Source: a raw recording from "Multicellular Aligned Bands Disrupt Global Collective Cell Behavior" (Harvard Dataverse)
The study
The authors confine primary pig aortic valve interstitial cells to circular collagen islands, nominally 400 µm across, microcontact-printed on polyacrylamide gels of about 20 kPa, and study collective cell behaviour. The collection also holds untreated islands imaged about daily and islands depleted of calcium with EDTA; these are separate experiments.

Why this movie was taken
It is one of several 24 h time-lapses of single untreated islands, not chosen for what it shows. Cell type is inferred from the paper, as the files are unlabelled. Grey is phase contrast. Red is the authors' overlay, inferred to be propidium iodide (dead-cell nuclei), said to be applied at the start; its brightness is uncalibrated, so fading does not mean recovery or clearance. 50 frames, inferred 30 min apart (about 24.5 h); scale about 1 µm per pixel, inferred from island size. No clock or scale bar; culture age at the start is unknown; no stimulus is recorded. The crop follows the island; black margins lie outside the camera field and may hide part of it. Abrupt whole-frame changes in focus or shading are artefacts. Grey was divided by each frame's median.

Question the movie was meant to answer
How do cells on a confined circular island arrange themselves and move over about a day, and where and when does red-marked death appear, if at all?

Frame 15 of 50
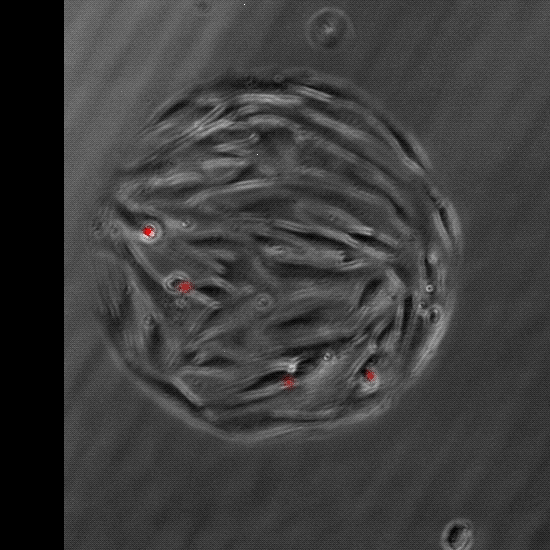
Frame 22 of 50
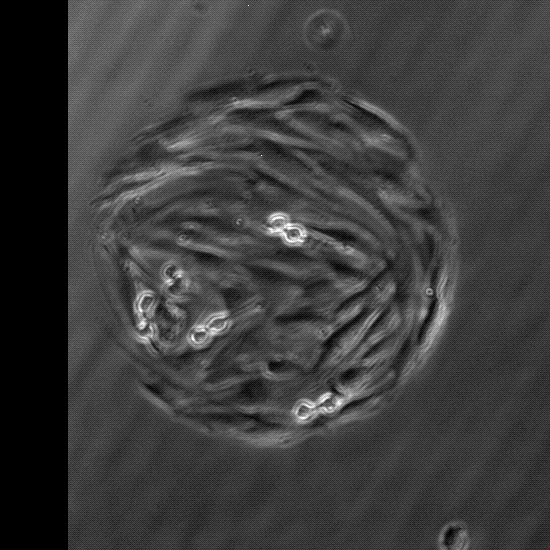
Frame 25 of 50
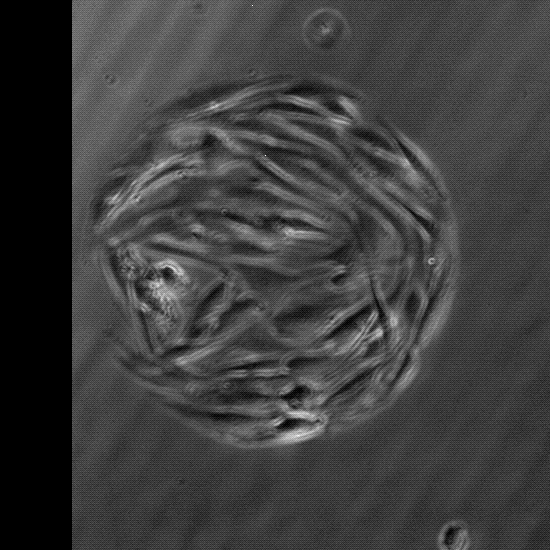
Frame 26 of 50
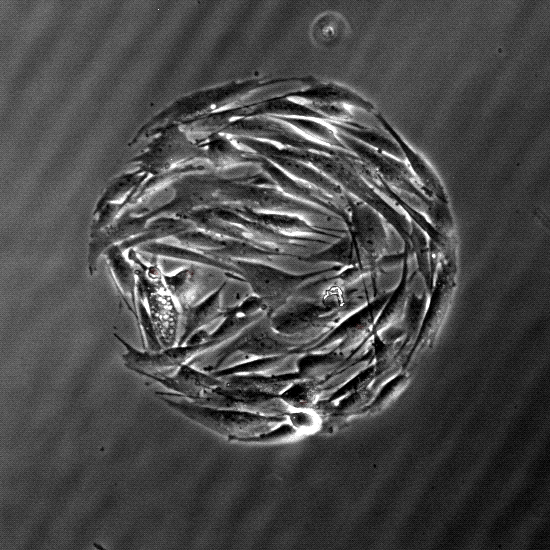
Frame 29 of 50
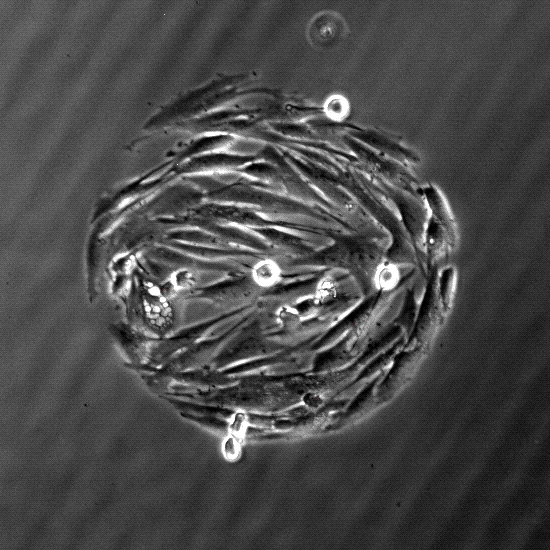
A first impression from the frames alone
The right-hand defect seems to move inward, then jump to the boundary and turn into a fan anchored at the rim. The notes treat the right convergence as enduring, but its position and form change. At frames 15-22 the apex of the streams lies roughly 70-80 µm inside the rim with cells arching around it, and by frame 27 a convergence lies farther inside. By frames 30-31 streams meet close to the rim, and by frames 41-42 long cells fan from a node there and few rim-parallel arches separate it from the edge. Nematic theory expects a +1/2 defect inside a disc with boundary-parallel cells. A fan ending on the rim suggests the defect was partly absorbed by the boundary, with local loss of edge alignment. Inward then outward motion would also mean that the effective active drive or the anchoring changed. The distances are rough eye estimates and the improved focus at frame 26 may affect the earlier ones.

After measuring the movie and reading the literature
Convergence point wanders but stays off the edge
On one round island of heart-valve cells, the right-hand spot where streams of aligned cells converge shifted inward and then outward over several hours, but a layer of edge-parallel cells remained between it and the boundary in every frame from 15 to 42.

Elongated cells lying parallel to the edge of a round island cannot be aligned everywhere; topology demands a total charge of +1, usually two comet-shaped +1/2 convergences. The first reader proposed that the right-hand convergence moved inward, jumped to the rim and became a fan anchored there, with lost edge alignment and perhaps a change in active drive.

What could not be tested comes first. Flow could not be measured reliably and no perturbation exists, so the drive is untested. The jump is fragile: in single frames 26-33 the detected core flips between an inner and an outer site by 30-40 um, and a +/-1/2 pair seen in 8 of 8 averaged frames at fine smoothing appears in 1 of 8 and 0 of 8 single frames at coarser smoothing. Averaging therefore made the curve look smoother than it is.

A slower change survives. The core lies 70-77 um inside the rim at frames 14-22, moves inward to about 100 um by frames 24-25, before the refocus at frame 26, and lies nearer the rim afterwards: 56-70 um at frames 31-37, 44-52 at 39-44, 55-60 at the end (microns assume 1 um per pixel).

The claim of a rim-anchored fan with lost edge alignment is not confirmed. In 28 of 28 frames of the claimed interval (15-42), at three smoothing scales and without averaging, the right core is at least 40 um inside the rim. Simulations show that a core at the rim would vanish from this analysis. At frames 39-42, cells 12 um inside the rim deviate from the tangent by at most 24 degrees, where a rim node gives 89. The number of edge-parallel layers does thin, then recovers by frame 50. This is not perfect anchoring everywhere: right-edge deviations exceed 60 degrees in 5 of 50 frames, all before frame 12, and the left convergence comes within 10-31 um of its rim in frames 14-25. A single edge layer under 10 um cannot be resolved.

All 3 sister islands hold two cores in 45-50 of 50 frames, and cores there also move by tens of microns and partly back. Passive elasticity predicts cores at 0.669 of the radius (PMC8767198), about 62 um from this rim, within the observed range. The simplest reading, inferred and not proved, is noisy wandering about a known position. The source paper could not be opened. What is left as new is only a time course of one such defect in valve cells.

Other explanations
1. Right defect partly absorbed by the boundary with local loss of edge alignment, frames 30-42 (first reader): about 5%. For: cells visibly fan towards the right rim at frames 38-43; extra near-rim core and 50-56 deg deviations 25 px deep at frames 39-40. Against: 0 of 28 frames with a right core under 40 px; 12-px deviation at most 24 deg at frames 39-42; the test detects a simulated rim node. A tangential layer thinner than about 10 px is unresolved. The left core (10-31 px, frames 14-25) was not followed further.
2. Change in active drive or anchoring: about 6%. Test needed: resolved flow, or perturbation; neither available. Block matching was inconclusive: an imposed shift was recovered but the gel control jumped by up to 14 px. Against: similar excursions in untreated sisters.
3. Detection, averaging or refocus artefact producing most of the curve: about 14%. For: single-frame flips of 30-40 px at frames 26-33; the frame-26 core is 111 px unaveraged but 77 px averaged; contrast and fitted radius change at frame 26. Against: inward motion is already in single frames 22-25 (81, 84, 96, 105) and the outer position is steady at three scales by frames 34-36; blurring frames 35, 40, 43, 48 moved the core by about 10 px or less. Blur at frame 30 did change the answer (57 to 98-104 px depending on scale).
4. Hand-over between two structures through a +/-1/2 pair: about 10% as a biological event. For: 8 of 8 averaged frames 26-33 at sigma 10. Against: 1 of 8 single frames at sigma 15, 0 of 8 at sigma 20; masked rounded cells and weakly textured spread cells lie there.

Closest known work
Nearest: PMC8767198 (opened, passages read): spindle-shaped cells in a disc with tangential anchoring; reviews Duclos et al. (two +1/2 defects, equilibrium r/R = 5^-1/4). Same: geometry, charge, typical position. What is left as new: only a time course of such a defect in valve interstitial cells. Duclos et al. itself was not opened.
PMC8478414 (opened, passages): rat fibroblasts on 344 um circles turn from circumferential to radial at the edge by 48 h; 3T3 cells stay circumferential. Same: printed circles, edge alignment. Differs: whole-edge radial order on stiff substrate.
PMC9637202 (opened, passages): wall defects and +/-1/2 nucleation at walls of confined microtubule active nematics, including discs. Differs: extensile, not cells; no resident right-hand wall defect was shown here.
PMC10019763 (opened, passages): motile and stationary +1/2 defects in contractile myoblast sheets. Differs: unconfined, ends in bilayering.

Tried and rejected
Unmasked field: the rim halo could force tangential order and net +1, so it was repeated masked; masked and unaveraged, net +1 falls to 39 of 50, so the earlier near-constant +1 was partly halo and averaging. Bead registration failed (correlation mostly 0.3-0.6), so distances use one circle per focus epoch. Block matching cannot support any statement on flow. A fixed angular sector for edge order gave 0.89 at worst in frames 39-44 and was replaced by a core-centred one. Excerpting: the claimed interval, frames 15-42, leaves out the early and left-hand edge lapses, which are reported above. Literature searches found nothing on this specific motion.

